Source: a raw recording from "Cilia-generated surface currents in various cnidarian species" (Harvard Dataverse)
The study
The authors filmed many live cnidarians, including corals, anemones, zoanthids, octocorals, hydrozoans and jellyfish, after applying fluorescent beads, to trace any water movement along the body surface and ask whether cilia contribute. There are usually three specimens per species; no treatments or controls are recorded.

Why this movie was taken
It is one recording of that survey, not chosen for what it shows, and may be uneventful. Guaiagorgia anas is a gorgonian octocoral, with branches bearing retractile eight-tentacled polyps. A concentrated suspension of 63-75 µm beads was applied at an unrecorded time. Single magnified colour view under red fluorescence lighting: beads are bright dots or clumps, and discs when out of focus; glow enlarges them. Cilia are not labelled and no tissue stain is recorded; tints depend on lighting. The round dark border is the edge of the optics. Orientation and µm/pixel are unknown. 300 frames, 0.1668 s apart, cover 54.0 to 103.9 s of a 217 s video, assuming 29.97 frames/s is real time; one frame in 5 kept, fixed gamma 0.7, excerpt chosen for a steady view. Beads can also move through sinking, leftover flow or animal movement, and can stick in mucus; whole-view shifts and focus or brightness changes can come from the camera or operator.

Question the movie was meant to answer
Do beads on or near the colony move, and if so where, in what direction, and in a way that suggests surface currents or some other cause?

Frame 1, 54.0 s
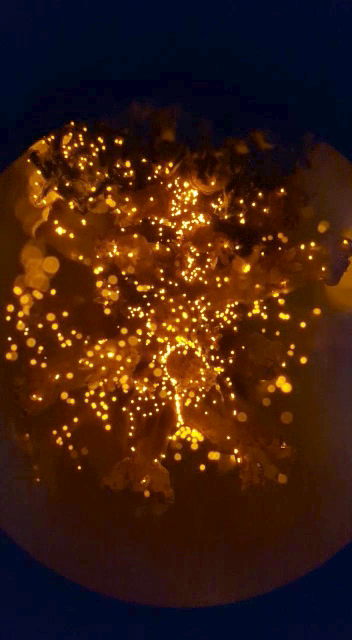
This gorgonian colony is many connected polyps set in a shared living tissue, the coenenchyme, stiffened by calcareous sclerites around a central axis. Each polyp can open a crown of eight pinnate tentacles around its mouth or withdraw into the coenenchyme. In octocorals generally, cilia line the pharynx, especially the siphonoglyph, and drive water into the gut cavity. Epidermal cilia and mucus may also move particles over the outer surface, and whether they do so here is what the beads are meant to test.

At the start, the colony already carries a heavy bead load. Beads sit densely on the irregular, folded tissue, which could be partly contracted polyps or tentacles, though no fully spread eight-tentacled crown is clear. Beads rim a rounded, mostly bare mound, probably a polyp or oral region, and a narrow file runs from it to a cluster at its end. Such lines could form where beads lodge in a groove, stick in a mucus strand or are carried along a ciliary track. Defocused beads beside the colony lie at other depths, either suspended or on out-of-focus surfaces.

A single frame shows where beads have collected, not whether they travel. Steady bead movement relative to neighbouring tissue would favour a surface current, whereas joint movement would point to the animal or camera.

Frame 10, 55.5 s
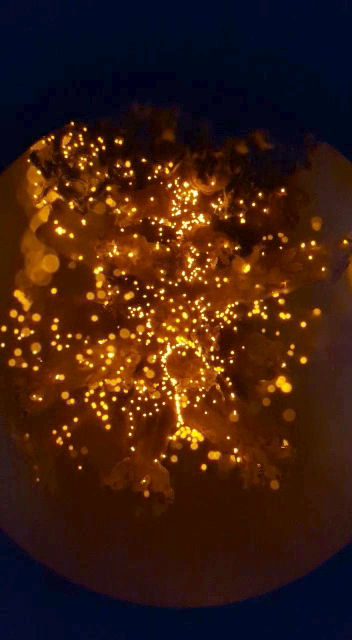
The colony holds still while the water around it moves: several beads off the focal plane drift past tissue and neighbouring beads that stay put, so neither colony nor camera movement explains the drift. Beside a small bead-covered tissue projection, perhaps a partly withdrawn polyp, a loose group of defocused beads slides steadily toward the colony's outer flank over 1.5 s, some sinking slightly in the view. Farther out, other beads shift by smaller amounts and in different directions, so the flow is not one uniform stream.

The sharply focused beads rimming the bare mound, and the file leading from it, keep their arrangement. That favours beads lodged in a groove or held by mucus over active transport along this line, at least for now. No polyp visibly opens or contracts. The drifting beads are probably suspended above or beside the tissue, where leftover flow, settling or cilia-driven water could carry them; this brief drift cannot separate those causes.

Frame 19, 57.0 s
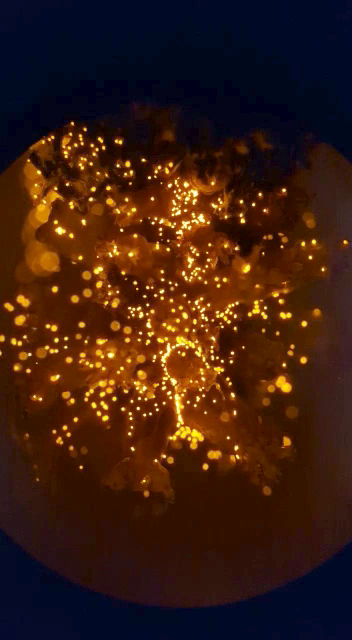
The water around the colony keeps moving while the colony holds still. The loose beads by the bead-covered projection continue toward the outer flank at a similar pace, passing tissue and a nearby lone bead that do not shift. Two defocused beads between this group and the bare mound also move outward, one rising slightly in the view, so settling alone cannot explain the drift.

At the outer flank, one bead slides outward past others creeping inward, and a small clump loosens. On the opposite side a blurred bead drifts inward. These opposed paths suggest sheared or recirculating water at several depths, probably leftover flow, though a weak ciliary contribution remains possible.

The beads rimming the mound and the file below it still do not advance, which further supports lodging or mucus adhesion there. No polyp visibly expands or withdraws, so polyp movement is an unlikely driver over this interval.

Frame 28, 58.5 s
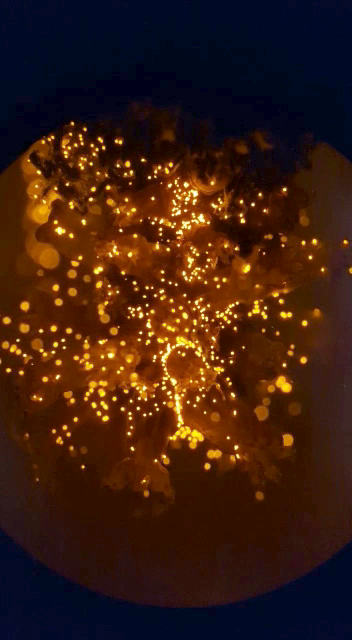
Water continues to shear past a still colony, and the clearest sign is now at the outer flank. The clump that had begun to loosen has come apart, with one bead carried outward while its former neighbour creeps inward. The neighbours probably lie at slightly different depths, in layers of water moving in opposite directions.

The loose beads by the bead-covered projection keep a nearly steady outward drift, and the nearest passes close to the lone bead, which stays put. Another blurred bead emerges beside the projection and follows them. Between the projection and the mound, one bead still rises as it moves outward. On the opposite side, beads at the colony margin take diverging paths, some sinking inward.

The sustained outward stream could include ciliary pumping, but flow reversing over such short distances fits leftover recirculation at least as well. The mound's rim and file remain fixed, so they show no surface transport there, and no polyp visibly moves.

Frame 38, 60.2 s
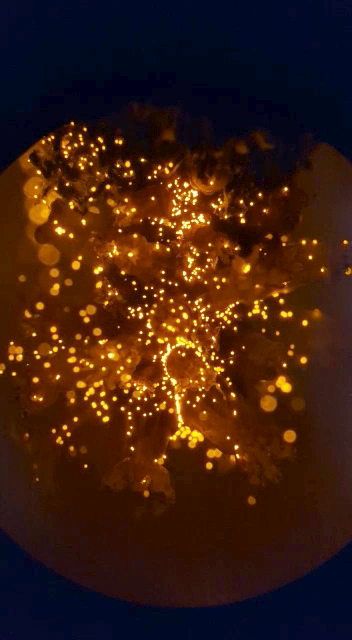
The colony remains motionless while the water around it shears, and the layering is now clearer. By the bead-covered projection, the loose beads keep their steady outward drift; one now overlaps a bead that has stayed put, while another sinks past the fixed lone bead. The blurred beads between projection and mound separate as they drift outward.

At the outer flank, two beads creep slightly inward and downward, then fade and shrink to slivers, as if slipping behind a tissue edge. This suggests the slow inward flow lies deeper, with faster outward flow nearer the viewer. Nearby, several beads gather into a tight group, so grouping here need not mean mucus has bound them.

On the opposite side, two defocused beads rise while another sinks inward. This divergence still fits leftover recirculation best, although cilia could contribute. The beads on the mound's rim and file remain lodged, giving no evidence of surface transport there.

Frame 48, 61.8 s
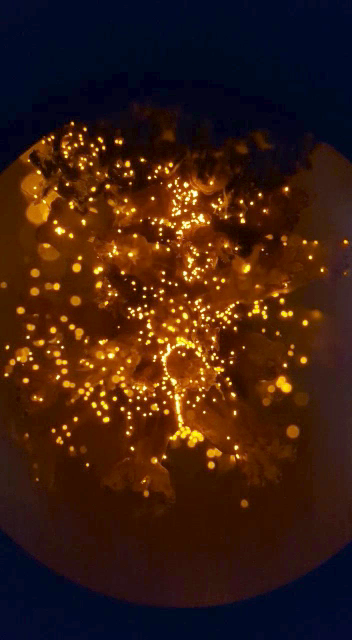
Two opposing water layers persist beside the colony, so the outward stream is sustained rather than a brief disturbance. By the bead-covered projection, the drifting bead that overlapped a fixed one has now separated from it. The blurred follower has crossed the fixed bead too, without displacing it or sticking, which suggests it passed at another depth. Beads between projection and mound also keep moving outward at a similar pace, some rising and others sinking.

At the outer flank, the tight group creeps inward, and a blurred disc moves inward and breaks into faint slivers. This supports a deeper return flow passing behind tissue. On the opposite side, two beads rise outward while one near the colony base sinks inward, and a large disc becomes partly hidden.

Leftover recirculation still explains these opposed paths best, but steady ciliary pumping could help sustain them. The mound's rim and file stay lodged. The colony is almost still, but beads on the rounded polyp beside the mound and on the tissue bordering the mound's rim have begun to shift together, by a small fraction of a bead width. That is far too slow to drive the stream, and probably reflects tissue settling or contracting.

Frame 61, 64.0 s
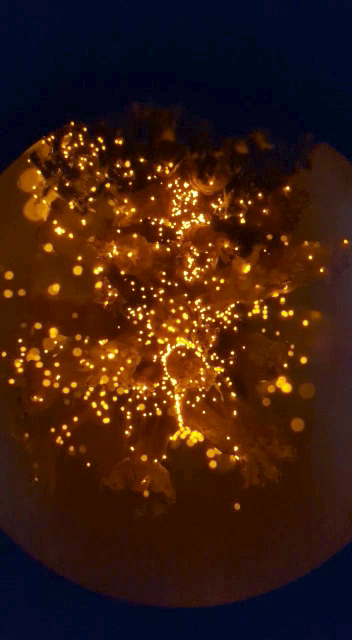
Outward flow past the colony continues and still carries beads by close to the tissue. Beside the bead-covered projection, three loose beads keep their spacing as they drift outward, while a fourth meets a fixed bead and begins to overlap it. Farther toward the mound, two beads slide outward over another fixed bead, and a dim one appears in the gap between projection and mound and follows at a similar pace. This spreading could fit ciliary pumping, but no source at a polyp mouth is visible.

Below this stream, the tight group creeps inward. A blurred disc takes shape where only slivers had shown, also edging inward against the outward beads, so opposite flows do coexist here, probably at different depths. On the opposite side, two discs rise outward while a bead near the base sinks inward.

Leftover recirculation remains the simpler explanation. The mound's rim and file do not advance, either because the water there is calmer or because the beads are held. The polyp beside the mound and the bead-dotted tissue bordering the rim keep creeping slowly in the same direction as each other, so the colony itself is moving slightly, though no polyp visibly opens or withdraws.

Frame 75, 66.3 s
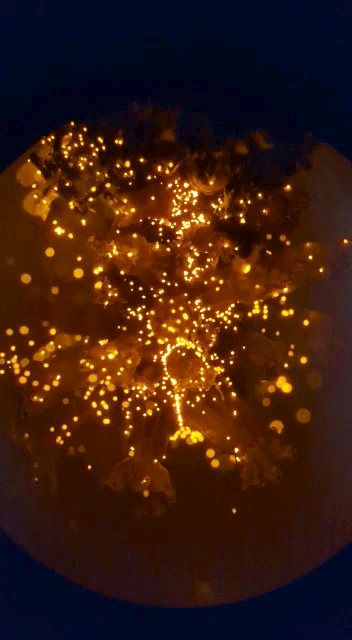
The outward stream persists and now clears beads away from the colony. By the bead-covered projection, three leading beads leave the view one after another. The bead that had overlapped another pulls free, rising slightly at a near-constant speed. At the flank, a second overlapping pair separates the same way, so neither pair was bound by mucus.

Lower on the flank, a loose row also moves outward while keeping its spacing, passing beads fixed to the tissue. Large blurred discs cross them inward and upward, strengthening the case for opposed flows at different depths.

The lone bead beside this stream barely moves, creeping by only a small fraction of its own width, so it is either held or suspended in much calmer water. On the opposite side, two discs still rise outward, and a crescent-shaped one appears as if emerging from behind tissue.

Leftover recirculation remains likely, though such steadiness keeps ciliary pumping possible. The mound's rim and file stay lodged. The flank polyp and the tissue bordering the rim continue their slow shared creep, many times slower than the stream.

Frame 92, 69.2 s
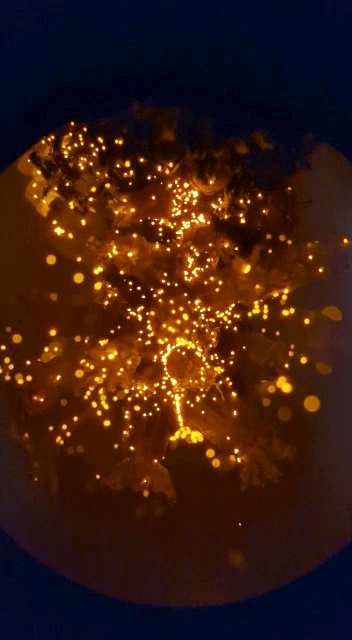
The outward stream is still drawing beads away from the colony at a nearly constant pace. A blurred bead that overlapped the bead-covered projection slides clear of it, rising as it goes, so it was not held there by mucus. A dimmer bead above it also travels outward but sinks. Higher on this flank, one disc leaves the view while rising, whereas three nearby discs mainly sink in the view, so the stream is not acting on them in the same way. Whether that is settling cannot be told, because the direction of gravity here is unknown.

On the opposite side, the crescent fills out into a dim disc that rises outward, supporting its emergence from behind tissue. Below the colony, a blurred bead rises outward while a sharper one sinks. This opposition in open water, away from visible tissue, points to bulk circulation. The stream's persistence means convection from the lamp is a possible driver, alongside leftover flow or ciliary pumping.

The mound's rim and file remain lodged, while the polyp beside the mound keeps creeping by a fraction of a bead width.

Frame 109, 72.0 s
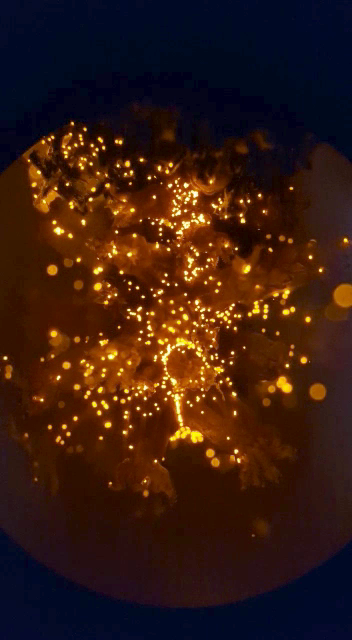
Water keeps carrying beads away from the colony, with opposed layers still in place but fewer beads in motion. Beside the bead-covered projection, a blurred bead drifts outward and upward at a steady pace, while most of the outermost group passes out of view. Farther out, two small beads slide outward across a large blurred disc that creeps inward and upward, so they must lie at different depths. Higher on this flank, two discs mainly sink in the view, as before.

On the opposite side, discs still rise outward. Below the colony, a rising blurred bead crosses the path of a sinking sharper one while both move sideways. These crossing paths fit bulk circulation, from leftover flow or possibly convection; ciliary pumping remains unproven.

Partial discs form and disappear here even away from distinct tissue edges, so clipping of defocused light could explain shapes I took as beads passing behind tissue. The mound's rim and file stay lodged. The flank polyp and the tissue bordering the rim creep on together, and a tuft high on this flank, probably a polyp's tentacles, begins to carry its attached beads outward.

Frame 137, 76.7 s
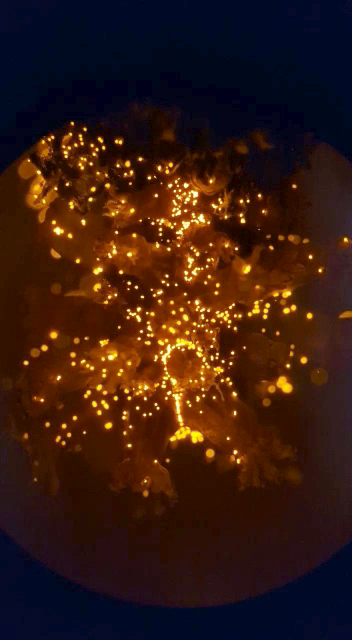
A polyp high on the flank unfolds part of its crown while water keeps flowing outward beside the colony. What had been a compact tuft spreads into several fringed fingers between 72.0 and 76.7 s, and a bead riding on it is carried outward by nearly a bead width. Beads and fingers shifting together show tentacles moving; passing bead light alone would not move the attached beads. The polyp is therefore extending despite its bead load.

The stream itself is sheared. Level with the mound, three loose beads move outward and upward at nearly steady but unequal speeds. A blurred one travels roughly twice as fast as its neighbour, overlaps it, then pulls ahead without either being deflected, so they probably lie at different depths. The third bead is sharper yet also fast, so focus alone does not tell us which layer moves fastest.

Higher on this flank, three discs mainly sink in the view and dim, so the stream is local. On the opposite side a disc rises as it fades. No bead path traces back to a polyp mouth, so leftover circulation or convection remains sufficient. The mound's rim and file stay lodged.

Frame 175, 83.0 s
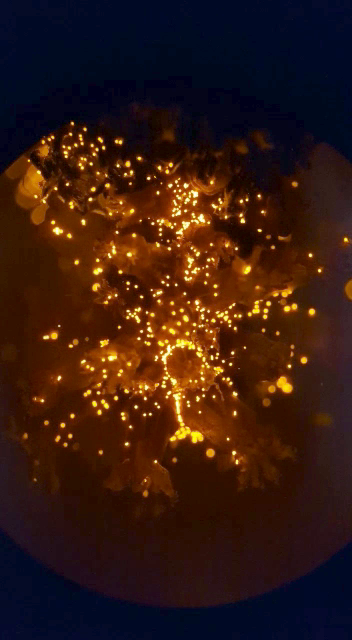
The outward stream beside the colony now turns back on itself, suggesting that the opposed layers belong to one circulating loop. Level with the mound, a blurred bead rises as it drifts outward, slows over about three seconds, then returns inward at a similar speed toward a nearly stationary bead. It sharpens on the way, so it probably also changes depth. A bead closer to the colony seems to make the same turn, while two faster ones leave the view outward and a small sharp bead still rises outward, so the flow has not simply reversed everywhere. Fewer beads now move, and most move more slowly than in the first stream.

Higher on the flank, the fringed tuft that had spread keeps moving its beads outward, by up to another bead width, so this polyp is still extending. Blurred discs at the colony edge swell, probably moving farther out of focus, while a crescent fills out, sinks and fades. A pale wedge beside the projection also fades, probably clipped bead light. Across the colony, one disc rises and another sinks.

A slackening, overturning flow fits leftover eddies; cilia remain possible but untraced. The mound's rim and file stay lodged, while the tissue bordering the rim and the neighbouring polyp creep on by about a quarter of a bead width.

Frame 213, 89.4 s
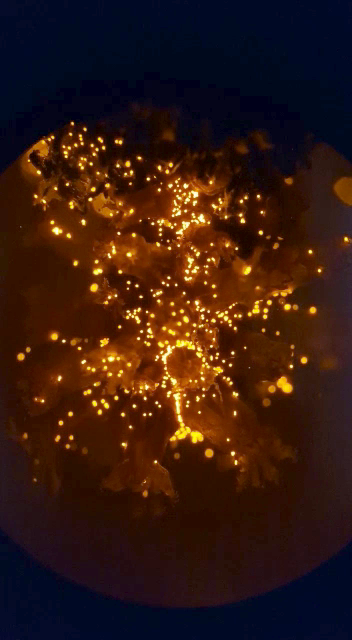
The circulating water beside the colony now shows a second turn, from outward flow into sinking. Level with the mound, a bead and a smaller follower trace nearly the same arc: each drifts outward, slows sideways, then curves downward, and the leader almost halts at the end. Both enlarge as they defocus, so they are probably changing depth too.

A third bead, which began next to the leader, goes the other way, passing inward across a bead that stays put and then slowing. Neighbouring beads parting like this fits layered circulation better than settling alone. On the opposite side, a dim disc and a large one farther out keep rising, so gravity cannot be the only driver.

Higher on the flank, discs drift inward and fade at the tissue, while a pale wedge beside the fringed tuft fills into a rounded patch; this is probably bead light clipped by its tentacles, which now move little. The slowing of the loose beads favours leftover eddies dying away, with ciliary pumping untraced. The beads on the mound's rim and file stay lodged. Beads on the tissue bordering the rim and on the neighbouring polyp shift together by about a quarter of a bead width, so slow tissue movement, not a surface current, probably carries them.

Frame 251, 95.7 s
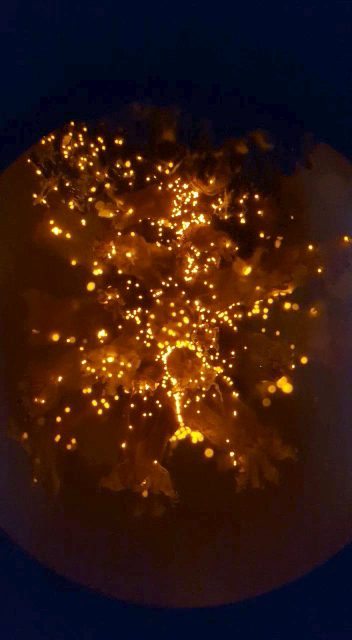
One polyp moves quickly here: the fringed tip standing up from the bead-covered projection folds down in about half a second near 93 s and does not come back up, leaving only a curved sliver beside it. Beads attached to the projection hold position, so this is local bending of a tentacle, which octocoral polyps do by muscle; a passing particle or spontaneous activity could have set it off.

Below it, a clump of beads at the upper edge of the rounded polyp beside the mound lifts away, rising about three bead widths while the polyp creeps the opposite way. The clump stays together as it turns and brightens, shedding one bead to a short distance behind, so mucus probably binds it. The polyp may have shed it, or water may have lifted it once loose.

Level with the mound, a blurred bead at the outer edge curves inward and upward, dimming as it goes. On the opposite side, a dim disc climbs until it overlaps a stationary bead, while higher up another bead sinks and sharpens. These remaining movements are slow and fit dying eddies. Higher on the first flank, a large pale patch shrinks and another re-forms smaller, probably clipped bead light. The mound's rim and file stay lodged.

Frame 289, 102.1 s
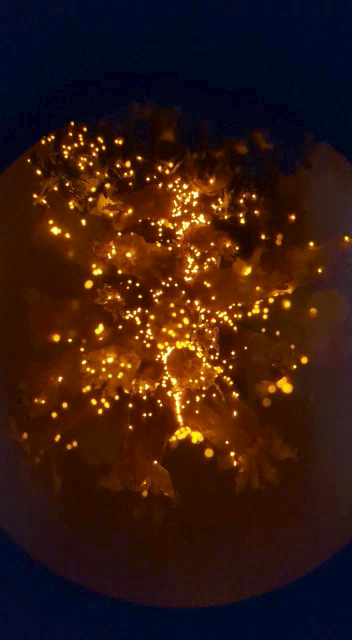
The colony shows more of its feeding anatomy as one polyp opens and another is lit from behind. The projection whose tip had folded spreads several frilly lobes around its attached beads, with a second fringe appearing on its mound side, so this polyp is rearranging or opening its tentacles under its bead load. High on the first flank, the pale patch beside the fringed tuft spreads, then gains a sawtooth notch that stays nearly fixed as the glow creeps upward and dims. The teeth fit pinnules, the side branches that in octocorals generally widen a tentacle's capture surface, and a fixed notch in moving light supports a suspended bead's light clipped by tissue.

The clump freed from the rounded polyp's edge rises a little more, then nearly stops, still followed by its single trailing bead. Other loose beads now move very slowly: a lower one sinks outward, and another fades over about three seconds with little sideways travel, probably leaving focus. A current this weak fits leftover eddies that have almost died away; steady ciliary pumping is untraced.

The mound's rim and file remain lodged, while the tissue bordering the rim still creeps slowly toward it.

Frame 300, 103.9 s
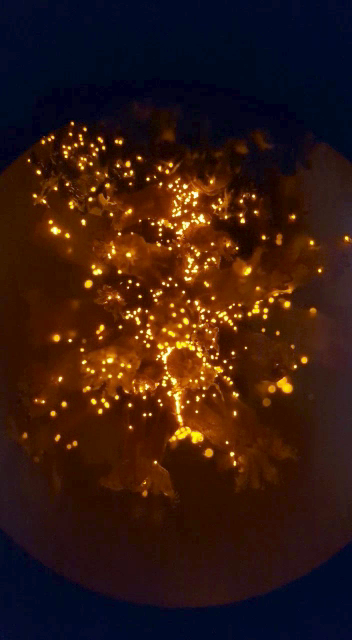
The colony is almost still at the end while the suspended bead's light drains away behind the probable tentacle. High on the first flank, the glow shrinks over about two seconds to a small hook, and a fainter patch below the sawtooth edge separates and dims. Neighbouring beads and tissue outlines hold position, so a bead drifting behind tissue or out of focus remains likelier than a tentacle folding, though a small tip movement cannot be excluded.

Elsewhere most beads barely shift, the freed clump hangs nearly motionless as it dims, and the frilly projection, probably a partly open polyp, keeps the spread shape it has reached.

Across this excerpt, water moved beside the colony in opposed and turning paths that slowed almost to rest, which leftover circulation explains best. The beads on most of the mound's rim and on the file never advanced, probably lodged or held by mucus. Beads on the tissue bordering the rim and on the neighbouring polyp did move, by nearly two bead widths in 50 s, but so uniformly and slowly that moving tissue is the likelier cause. This movie therefore gives no clear evidence of ciliary surface transport, but cannot rule out currents just above the tissue.

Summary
This gorgonian colony is a set of polyps in shared tissue. In octocorals generally, cilia can move water into the polyps and mucus can hold particles on the surface. From 54 to 72 s, suspended beads drifted steadily outward beside a bead-covered projection, while others crept inward, probably at different depths. By 83.0 s one bead had turned back, and by 89.4 s two had curved into sinking. The flow then died down: moving beads on that flank fell from about two bead widths per second, until about 69 s, to well under one after 89 s, and most had left the view or focus. The mound and the file of beads below it stayed fixed, so the camera was steady, but the colony was not quite still. A rounded polyp and the tissue bordering the mound's rim crept together by nearly two bead widths in 50 s. A polyp high on the flank spread fringed tentacles, most clearly at 72 to 83 s. The projection folded one fringed tip in about half a second near 93 s, then spread frilly lobes. A clump of beads lifted off the rounded polyp's edge between about 89 and 99 s.

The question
The movie answers partly. Beads near the colony did move: mainly outward on one flank (54.0, 60.2 and 69.2 s), with inward, rising and sinking paths alongside, then turning paths (83.0 to 95.7 s). The fixed mound rules out camera shift, the colony's creep is tens of times slower than the stream, and opposed directions rule out settling alone, whichever way gravity lies. Opposed paths, some in open water below the colony, and the decay toward rest fit leftover circulation best; convection is possible. Ciliary flow can also loop: in black corals it forms vortices about 0.25 to 0.5 mm across (PMC13319206). The turning paths here span more than ten bead widths, probably larger than that. Beads on the file and most of the rim show no transport. Those that crept beside the rim moved uniformly, and shading between them seems to shift too, so moving tissue is likelier than a surface current, without being proved. Ciliary driving is neither shown nor excluded: there is no control, and lodged beads cannot report flow just above them.

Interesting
1. The mound stays mostly bare inside a persistent ring of beads. It is probably a polyp seen end-on, because another colony of this species, filmed the same way, shows end-on polyps with radial folds and few beads on their oral ends. Whether the surface sheds particles or simply lets them slip into the surrounding groove is uncertain. Filming from bead addition, with smaller tracers and a killed colony for comparison, would test this.

2. A clump of beads at a polyp's edge stayed in place until about 88 s, then rose about four bead widths as one body while the polyp crept the other way. Mucus shedding could do this, or water lifting a loose clump. The movement is clear; the cause is not. Mucus staining and gentle flushing would separate these.

3. Polyps kept moving and partly opening under a heavy bead load, including one quick fold of a tentacle tip near 93 s and the spread lobes that followed. The fold is clear, but its trigger is unknown: bead contact, light or spontaneous activity. Brightfield filming before and after adding beads, with a bead-free control, would test it.

